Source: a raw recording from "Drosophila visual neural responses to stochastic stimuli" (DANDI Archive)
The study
The authors image neurons of the motion-detection circuit in the optic lobe of living fruit flies by two-photon microscopy during visual stimulation. They alter ion channel expression in single cell types to ask how input timing relates to the speed tuning of T4 (light edges) and T5 (dark edges) cells.

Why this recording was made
It is one of many. By its label (T4T5_GC6f_Mi1) it is a genetic control, a female with the Mi1 driver and no manipulation. T4 and T5 carry GCaMP6f, brighter when calcium rises. Left: fluorescence, fixed contrast. Right: dF/F against each pixel's 25th percentile in this clip, -39.6% (black) to +318.1% (white), dim pixels damped. The clip covers 0 to 59.69 s (195 frames, each averaging 4 raw frames; raw frames 1-780 of 11199), so fast events are blurred. Times assume 13 Hz; the series header says 3 Hz, taken to be an error. Stimulus identity and times in this clip and the scale are not stored. Frames appear already motion-corrected, so black margins or jumps can occur; horizontal stripes or uniform flicker are probably stray stimulus light. No structures are labelled. Not chosen for content; it may be uneventful.

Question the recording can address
Does T4/T5 calcium fluorescence change during this minute in a control fly, and if so where and when?

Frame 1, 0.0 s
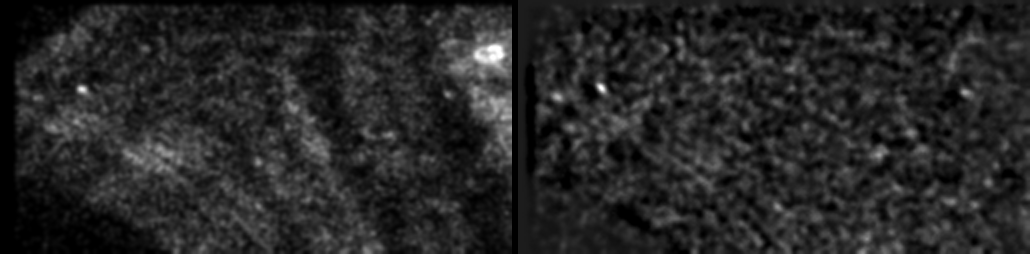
T4 and T5 are the fly's first strongly direction-selective neurons. From other work, T4 dendrites compare signals from neighbouring columns in the medulla's deepest layer to detect moving light edges, while T5 dendrites do the same for dark edges in the lobula. Both send axons to the lobula plate, where four layers each collect one preferred direction (PMC5582866). Mi1 is a major excitatory input to T4, and the timing of such inputs helps set the preferred speed. Here the Mi1 driver is present but alters nothing, so this fly shows how the intact circuit behaves. GCaMP6f reports calcium entering T4 and T5 as they depolarise.

The T4/T5 processes are now mostly near their resting calcium level, with only fine-grained fluctuation in dF/F. A bright oblique band lies on the near side of a dark gap; across the gap run two fainter parallel strands, an inner one beside the gap and an outer one nearer the brightest, ring-like structures, which are perhaps cell bodies with dark nuclei. T4 and T5 cell bodies sit in the cortex behind the lobula plate (PMC6797552), so the bands are probably lobula plate layers. The possible cell bodies barely register in dF/F. One tiny spot in the dim neuropil stands above baseline, but it is a compact, indicator-rich structure, so slight displacement of the tissue could produce this as easily as calcium.

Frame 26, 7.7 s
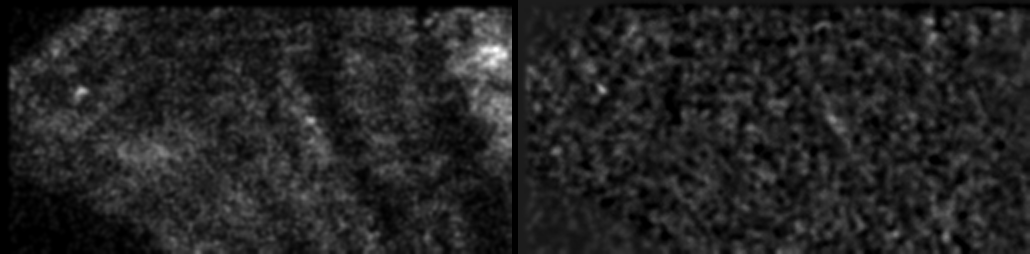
The T4/T5 population stays near resting calcium through these eight seconds: no band of neuropil brightens as a whole, so any visual drive present is too weak, or too brief after averaging, to show.

The one small spot keeps its place throughout, which makes pure noise unlikely. It fades from its initial level over about 2.5-4 s, is brighter at 5.2 s, weak at 6.5 s and brighter again at 7.7 s. A single axon terminal or varicosity with spontaneous calcium entry could do this, but so could a small, indicator-rich structure slipping in and out of the focal plane.

At 7.7 s a short stretch of one oblique neurite band also rises slightly above baseline. Local calcium entry into a few neighbouring processes is possible. However, the bright, probable cell body loses its compact outline in the same frame, suggesting that the tissue shifted, so I would not yet call this a response.

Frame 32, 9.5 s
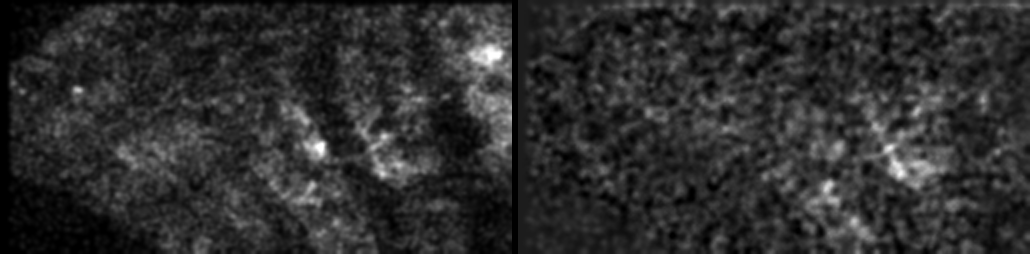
T4/T5 processes now show their first convincing calcium rise. The neuropil stays quiet until about 8.6 s, then faint patches emerge near 8.9 s, are clear at 9.2 s and are stronger and wider at 9.5 s. They lie in the lower parts of the near-side band and of both strands across the gap, and a thin, branching neurite at the gap's edge also lights up. Fluorescence rises there while the far neuropil and the bright probable cell body change little, so general brightening does not explain it.

Light outside the tissue, probably spilling from the stimulus screen, starts to climb at about 9 s after eight steady seconds. The response therefore begins as the scene brightens, which makes visual drive more likely than spontaneous activity. GCaMP6f usually rises faster than the 0.6 s seen here, so neighbouring cells are probably being recruited one after another, as by a light edge entering one part of the retinotopic map. Brightening would suit T4 better than T5, but the two share these layers and cannot be told apart here.

The neurite brightening at 7.7 s was gone by 8.0 s and does not count as the start of this response.

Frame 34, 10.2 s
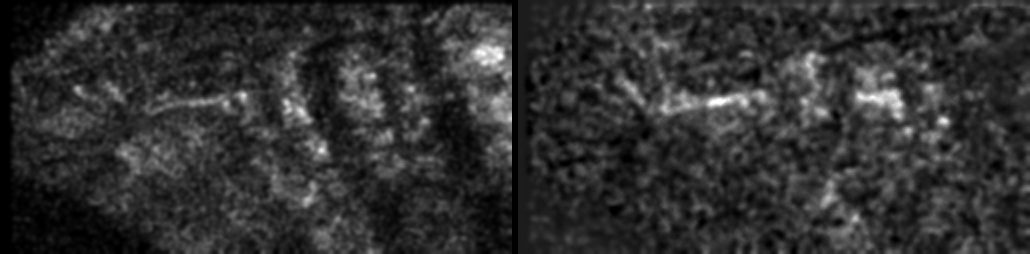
The T4/T5 response is now moving through the tissue rather than simply growing. At 9.5 s calcium was highest in the lower half of the near-side band and of both strands across the gap. By 9.8 s higher parts had joined in, and by 10.2 s these dominate; the lower inner strand has largely faded, while the lowest patches of the near-side band are weaker but still raised. Because position along the neuropil maps visual space, an edge sweeping across the eye would recruit neighbouring columns this way. The light outside the tissue is still climbing, in keeping with a bright edge still crossing the screen.

A long, thin neurite lights up at 9.8 s, running through the dim neuropil toward the bands at the height the activity has just reached; at 10.2 s a shorter process brightens beyond its far end. A faint line along the same course was already visible at rest, so the fibre was in the focal plane before it brightened, and calcium entry explains it better than a focal shift. It is probably a T4 or T5 axon or the fibre linking its dendrite to the cell body; which way the signal travels is unresolved at this frame rate.

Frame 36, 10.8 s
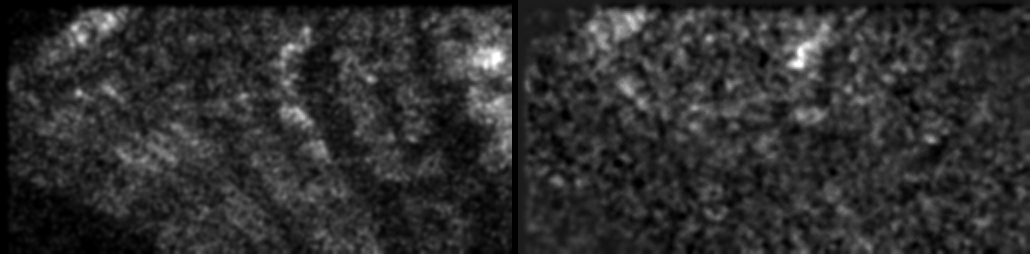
The T4/T5 calcium wave reaches the upper end of the near-side band, then subsides. That upper stretch peaks at 10.5 s; by 10.8 s it is weaker but extends slightly farther up, while the patch below it has mostly faded. This completes an upward sweep that took about 1.3 s from the lower end, as expected if an edge kept moving across the retinotopic map.

The strands across the gap no longer keep step: they drop sharply by 10.5 s, having climbed only part of the way, and are near baseline at 10.8 s. Calcium clearance and GCaMP6f decay could account for the fall once drive ends. The mismatch might reflect layers with different direction preferences or different coverage of the map.

The long neurite fades over the same interval, so its signal was brief; the short process beyond it outlasts it. Tissue at the far upper margin brightens from 10.2-10.5 s and roughly doubles in fluorescence by 10.8 s. It lies on the side away from the cell bodies, where T4 or T5 dendrites would be expected, so it could be dendritic calcium from a neighbouring part of the map, though nothing labels it.

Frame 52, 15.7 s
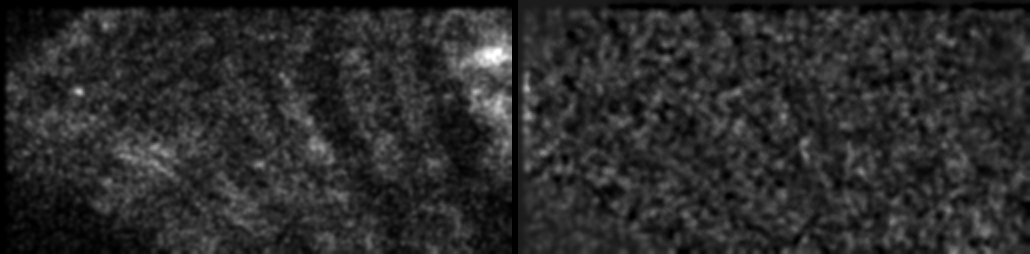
The T4/T5 response ends and the neuropil returns to rest. The last active stretch of the near-side band is back at baseline by 11.7 s, less than a second after it was clearly raised. That is compatible with input stopping, calcium being cleared and GCaMP6f decaying over a few hundred milliseconds. The tissue at the far upper margin outlasts it, still raised at 11.7 s and nearly settled by 12.3 s, so it was transient too, probably through later input.

The light outside the tissue keeps climbing until about 14 s and then stays high, yet the terminals are already at rest. They therefore do not report brightness itself, as expected of cells that respond to a passing edge and not to steady illumination. The edge has probably left the part of the map imaged here.

A compact, indicator-rich spot in the dim neuropil dims a little at 11.1-11.7 s and is distinct again from 12.0 s, so the tissue moved slightly, which does not explain the ordered spread. No band recruits again through 15.7 s, and the faint streak beside the gap then is weak and coincides with a small shift, so I would not count it as a new response.

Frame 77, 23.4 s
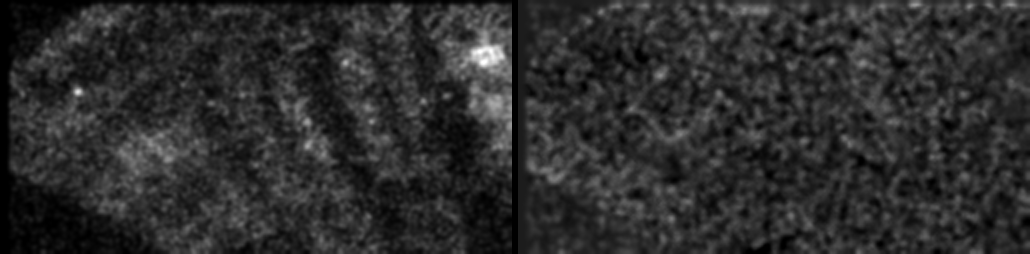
T4/T5 processes stay at rest for about another five seconds, then produce a second calcium episode confined to one layer-like strand. Nothing stands above baseline at 16.9-20.9 s. At 21.8 s a compact, intense patch appears in the middle of the inner strand across the gap; by 22.5-22.8 s the strongest spots lie well above it, and at 23.1 s only weak traces remain near the upper end. Activity thus climbs the map within about 1.3 s, while the near-side band and the outer strand hardly join in. Recruitment of a single strand fits motion in one layer's preferred direction.

The light outside the tissue is now falling after a long plateau, so this response goes with darkening, which would favour T5. The first went with brightening and used three bands.

A thin fibre leading toward the gap lights up with the first patch at 21.8 s, and other thin lines appear higher as the activity climbs. Tissue near the far lower margin brightens at 22.5-23.1 s, though it stayed quiet in the first episode, whereas the upper margin does not. A different set of dendrites or axons, perhaps those of T5 in the lobula, is a possible reading. All have nearly settled by 23.4 s.

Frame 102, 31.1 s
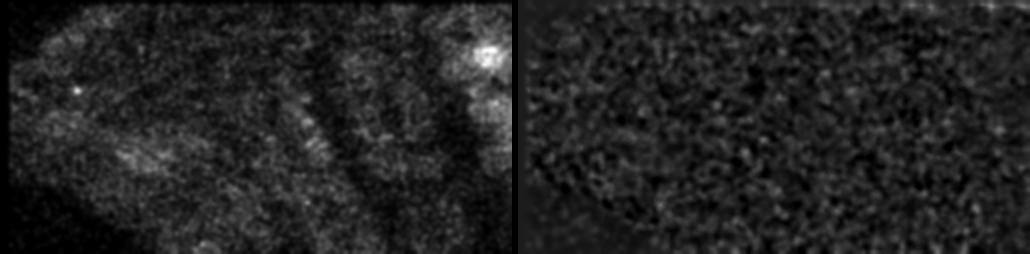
T4/T5 calcium stays at rest over most of the nearly eight seconds after the second episode. The near-side band and the inner strand remain at baseline, so the brightness of the near-side band reflects indicator content and resting calcium rather than ongoing drive. The same holds for the small spot in the dim neuropil.

One group does respond: the uppermost part of the outer strand across the gap rises by roughly 80-100% between 25.5 and 27.1 s, strongest at 26.8 s, and is back at rest by about 28 s. It sits farther up the map than the patches of 22-23 s, so the same darkening event may have reached it later, and its different strand suggests a different preferred direction. It lies close to the imaged edge, so movement could add to it, but it persists for over a second.

The light outside the tissue finishes falling at about 26 s and then stays at its lowest level, and the terminals stay silent with it. As with steady brightness, steady darkness does not drive these cells. The edge strip at 29.8 s coincides with a frame shift and reflects movement.

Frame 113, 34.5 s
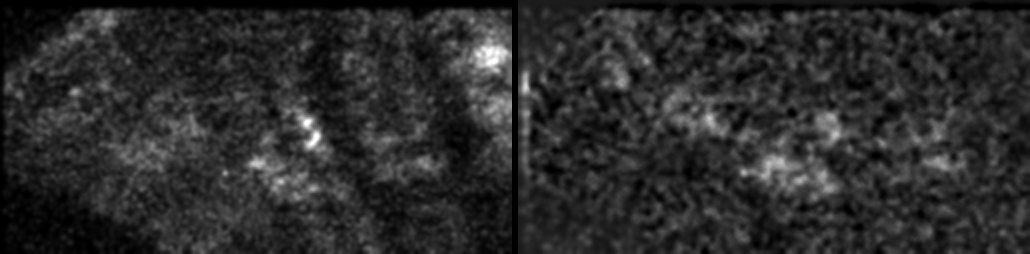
T4/T5 processes begin a third calcium episode after resting through 32.6 s. A diffuse patch in the upper neuropil, on the near side of the gap, rises at 32.9-33.2 s; by 33.8 s it has dimmed and spread while a fainter patch emerges lower down. By 34.5 s that lower patch is a strong cluster, joined by a short stretch of the near-side band, a patch deeper in the dim neuropil and a weaker one in the outer strand across the gap.

The light outside the tissue starts to climb at about 33 s after some six seconds at its lowest level, so, like the first episode, this one begins as the scene brightens. The upper-to-lower order is roughly opposite to the first episode. A light edge crossing the retinotopic map the other way could produce this, but the upper patch lies in a separate, fainter band on the near side, and two independent activations remain possible.

The tissue shifts a little at 34.5 s: blank and bright margins appear and the small indicator-rich spot dims. However, the lower cluster began earlier and the bright probable cell body barely changes, so real calcium entry is likely.

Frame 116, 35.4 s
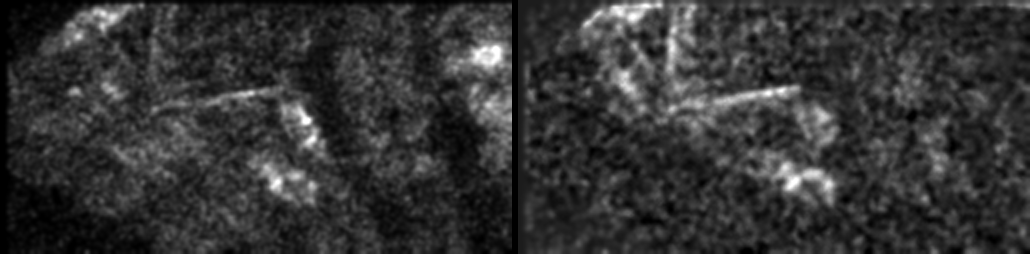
T4/T5 calcium now mostly builds in place. The lower cluster and the short stretch of near-side band stay raised for the full second and grow modestly, and the patch across the gap remains weak. Because GCaMP6f decays over a few hundred milliseconds, these terminals are probably still receiving input, and the light outside the tissue is still climbing, so the stimulus is probably still crossing the screen. No sweep along the band is visible over this second; a slower edge, or motion in a direction that holds the same columns active for longer, could explain that.

The long neurite returns, first near the band at 35.1 s, then along its length by 35.4 s, on the same course as at 9.8 s, with an upright process near its far end. Tissue at the upper margin brightens too, as it did at 10.5-11.7 s. The neurite is faintly visible at rest along this course, so it need not have moved into focus. Repeated brightening of the same fibre and the same margin, both times while the scene brightens, fits calcium in T4 cells whose dendrites, fibres and terminals are active together, although the cell type is not labelled.

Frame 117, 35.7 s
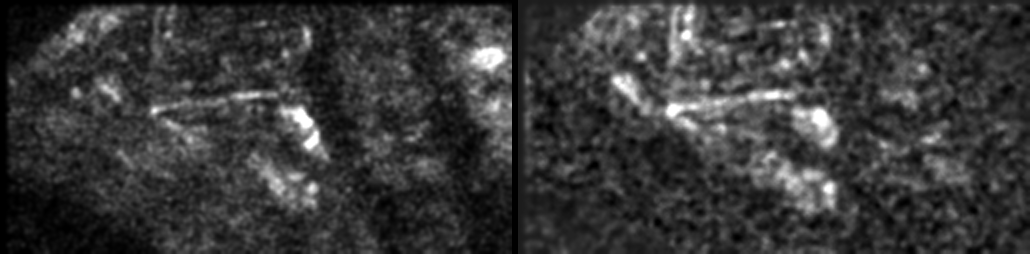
T4/T5 calcium now rises fastest in the near-side band. Its middle stretch brightens in both fluorescence and dF/F within about 0.3 s, and its lower end rises too, while the cluster deeper in the neuropil stays about as strong as before. Activity is therefore spreading toward the band and not simply moving up it. Fresh input to more of the band's terminals, while the deeper group is still driven, would look like this.

The long neurite is now continuous to a bright point at its far end, where a second, fainter process diverges, so it is probably a branching arbor or several fibres meeting. A curved process also appears at the gap's edge above the band, and the upright process is still bright. The upper margin has just passed its peak. The cell bodies keep their outline and the tissue shifts sideways very little, so a focal shift is not needed to explain these fibres; T4 and T5 cells taking part in the same response would light up their fibres and terminals together.

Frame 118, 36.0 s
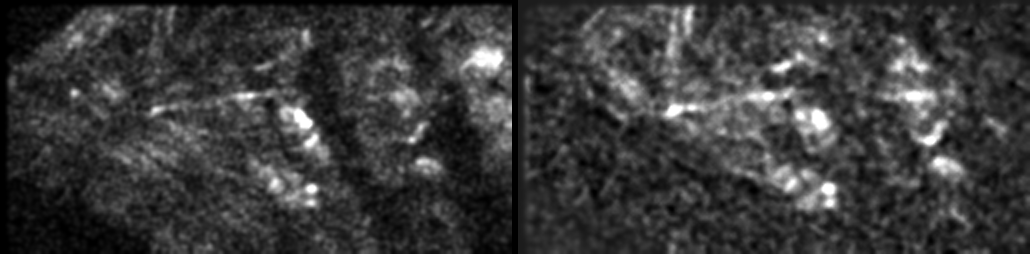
T4/T5 calcium now rises strongly across the gap, so this third episode recruits the second side late. Within about 0.3 s, tissue that was only weakly raised at 35.7 s shows a strong sideways streak, a hooked process below it, a compact patch lower down and a weaker cluster above, in both fluorescence and dF/F. All lie in the outer strand, nearer the cell bodies; the inner strand, which alone responded at about 22 s, takes little part. The near-side band stays active and its lower end is still rising.

The two strands across the gap can therefore be driven separately, as layers with different preferred directions would be, and a change in the direction or position of motion could bring in the outer one now. In the first episode all three bands rose almost together, so this is not a simple repeat of it.

The long neurite remains bright while an oblique process appears above it. The streak and hook may be distorted by slight movement. The bright probable cell body is now raised by nearly a fifth, having climbed gradually over two seconds. That is far less than the outer strand and could be calcium in the cell body or light spilling from active tissue out of focus.

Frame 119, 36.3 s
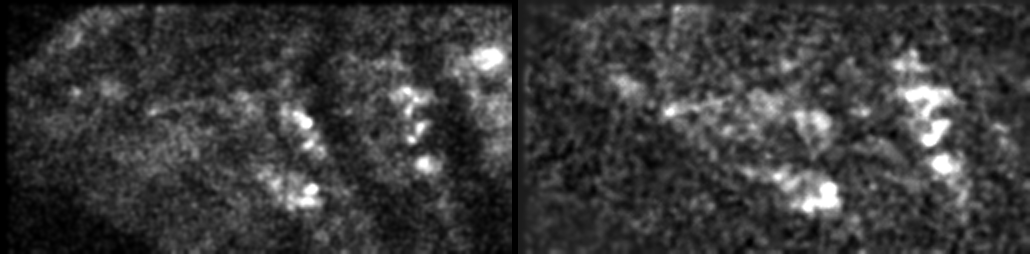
T4/T5 calcium is still building in the outer strand across the gap while the middle of the near-side band begins to decline, so the balance of activity has moved from one side to the other within about 0.6 s. The streak and hook of 36.0 s have become a broader chain of compact patches, brighter in both fluorescence and dF/F, and the patch below them has strengthened too. These look like clustered terminals, so the earlier sideways streak was probably distorted by movement.

The near side is not simply shutting off: as its middle stretch fades, its lower end grows to more than triple its resting signal. Active columns are therefore shifting down the near-side band while the outer strand rises, as if motion in one direction were still advancing over the map.

The long neurite and the oblique process above it fade just as the patches strengthen. The fibre's calcium probably clears faster than that of terminals still receiving input, or its column is no longer driven. The bright probable cell body is raised by about a quarter, a slow change that is small beside the two- to threefold rise in the patches, so general brightening cannot explain them.

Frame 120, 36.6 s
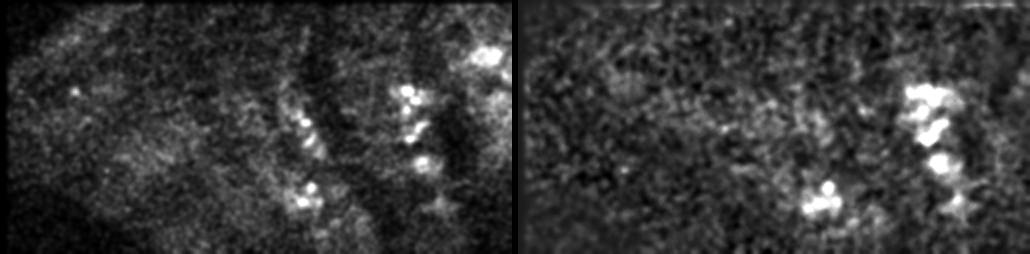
T4/T5 calcium is now concentrated in the outer strand across the gap, where the chain of patches stays strong and the active zone slips downward: the weak cluster at its upper end fades while a fainter patch below the chain brightens. The near-side band does the same, its middle stretch declining while its lowest part reaches its highest level. Neighbouring terminals on both sides are probably being recruited in sequence, opposite to the first episode's upward spread, as reversed motion over the retinotopic map might produce.

The middle of the near-side band has lost about half of its peak rise but is still clearly above rest. The lower cluster shrinks to its compact spots, which are probably still driven or slow to clear.

The light outside the tissue is close to the top of its climb, so whatever brightens the scene has nearly finished crossing the screen. The long neurite is gone while the patches persist, so fibre and terminal signals have separated in time. Different columns or a faster decay in the thin fibre would explain that.

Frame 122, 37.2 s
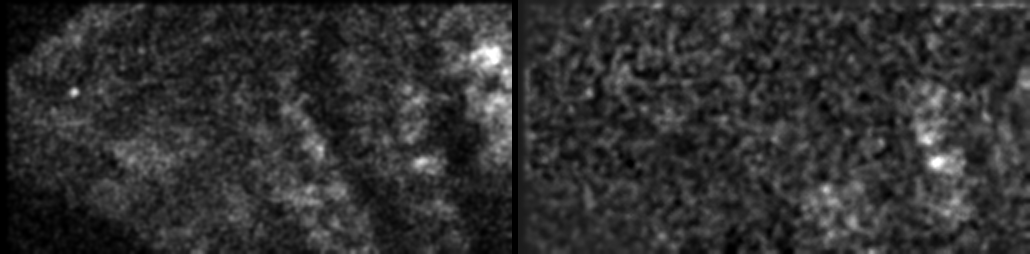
T4/T5 calcium is now falling on both sides of the gap, so the third episode is ending. The chain across the gap stays strong at 36.9 s, then drops steeply by 37.2 s, while the compact patch below it declines less and is now the strongest signal. The lower near-side cluster begins to fade earlier, dimming by 36.9 s and leaving only a diffuse, weak rise. Loss of input, followed by calcium clearance and GCaMP6f decay, would produce a fall this fast. The surviving patch probably received input later or more strongly, or clears calcium more slowly.

The signals that last longest lie at the lower ends of both the near-side band and the outer strand. The fainter patch below the chain weakens from 36.6 s but is still raised at 37.2 s. The order of decay thus agrees with the downward spread seen at 36.6 s, as if the edge were leaving the imaged part of the map at its lower end.

The light outside the tissue has reached its plateau, so drive ends as the scene stops brightening. The small indicator-rich spot dims at 36.9 s and returns at 37.2 s, a sign of slight movement that cannot account for a decline this large and ordered.

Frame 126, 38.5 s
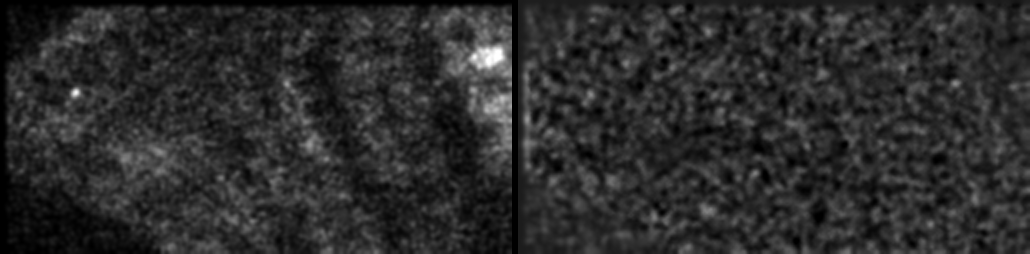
The T4/T5 processes finish their third episode and return to rest on both sides of the gap. The strongest patch across the gap collapses within about 0.3 s: by 37.5 s only a weak, diffuse rise remains there, with a faint remnant of the lower near-side cluster. From 37.8 to 38.5 s neither group stands out from the fine-grained fluctuation in dF/F. The episode therefore lasted a little over 4 s, longer than the first, with different groups of terminals active in turn.

Loss of input followed by calcium clearance and GCaMP6f decay probably explains the fall, although such a steep last step might also include a small focal shift. The patch outlasted its neighbours only briefly and then fell quickly, so slow clearance, which I had offered for it, now looks unlikely; later or stronger input fits better.

The near-side band stays faintly visible in fluorescence, as resting indicator signal. The small indicator-rich spot dims at 38.2 s and returns without any recruitment of the bands, so its flicker alone does not mark a response.

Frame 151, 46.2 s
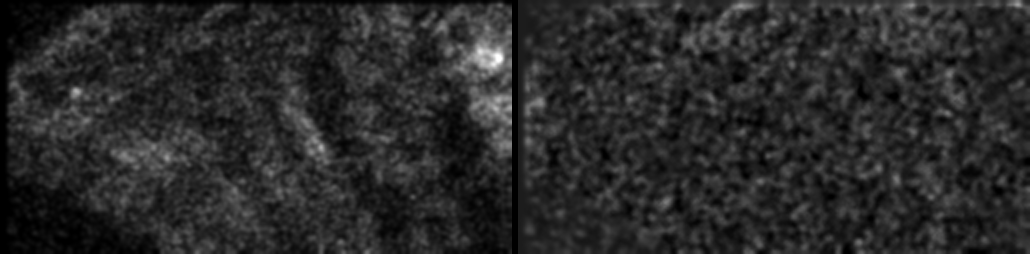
T4/T5 processes stay at rest for the whole interval after the third episode: neither side of the gap rises as a group in dF/F, and the chain of patches does not return. Resting calcium therefore looks stable once the terminals have cleared, with no sign of a lingering rise from four seconds of activity.

The light outside the tissue stays at its high plateau until about 45 s, and the terminals ignore it. This is the same behaviour as at 14-20 s: steady brightness does not hold these cells active.

At 46.2 s the near-side band forms a smoother, more continuous streak in fluorescence, but dF/F there stays flat, and a slight shift probably explains it. The extreme upper end of the outer strand rises faintly in the same frame, too weakly to call a response.

By then the outside light has begun to fall. The three episodes so far began about 12 s apart, alternating between brightening and darkening, which suggests a regular stimulus sequence more than spontaneous activity. If so, this new fall is the kind of event that could drive the next response.

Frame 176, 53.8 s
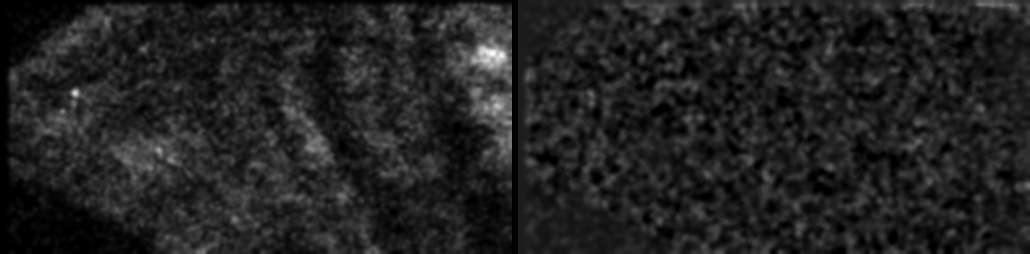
T4/T5 processes produce a fourth calcium episode while the light outside the tissue falls. It starts away from the bands: at 47.7 s a long, arched neurite lights up through the upper neuropil, on a different course from the earlier long neurite, together with a patch at the far lower margin. The neurite fades over 48.0-48.3 s while the lower tissue brightens progressively inward. A faint line along the arch was visible at rest, so calcium entry explains it better than a change of focus.

Only at 48.6 s do terminals respond, as a compact group of about five patches around a dim centre in the outer strand across the gap; they stay raised through 49.2 s and fade at 49.5 s. A weaker patch then peaks at the strand's upper end at 49.8 s, and a short, straight neurite flashes in the dim neuropil at 49.8-50.2 s. The near-side band and inner strand stay quiet, so one layer's direction was probably driven.

The far lower margin also brightened in the second episode, the other one during darkening, whereas the upper margin did so only during brightening. Separate T5 dendrites in the lobula and T4 dendrites in the medulla would behave this way, but neither is labelled. All are at rest by 51.4 s.

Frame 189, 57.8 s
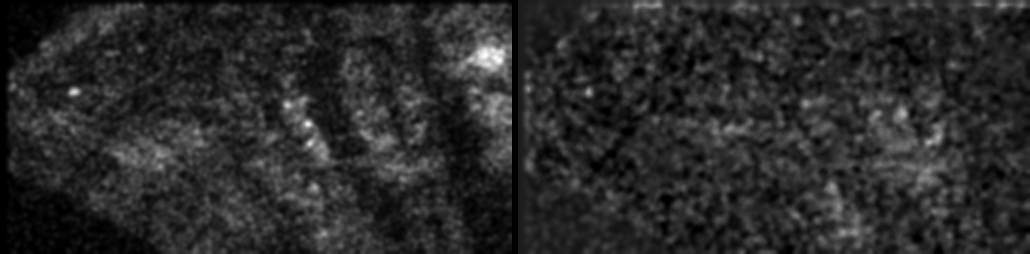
T4/T5 processes begin a fifth, weaker calcium episode after resting through 56.0 s. A small patch in the upper neuropil, on the near side of the gap, rises at 56.6 s and is joined by a thin arched process at 57.2 s, when diffuse signal also appears low on both sides of the gap. At 57.5 s a compact patch low across the gap roughly doubles its fluorescence, with a weaker one low in the near-side band. By 57.8 s the upper patch has faded, while calcium has spread higher on both sides.

The light outside the tissue begins to climb again at about 57 s, so, like the first and third, this episode starts as the scene brightens. The low start on both sides and the upward spread closely resemble the first episode, as if an edge of the same kind were crossing the map in the same direction. The upper near-side patch also led the third episode, so it may be a group that responds early to brightening from darkness.

A faint sideways smear at 57.8 s implies slight movement or stray light, but the patches were compact and ordered before it, and the bright probable cell body stays flat, so calcium entry is likely.

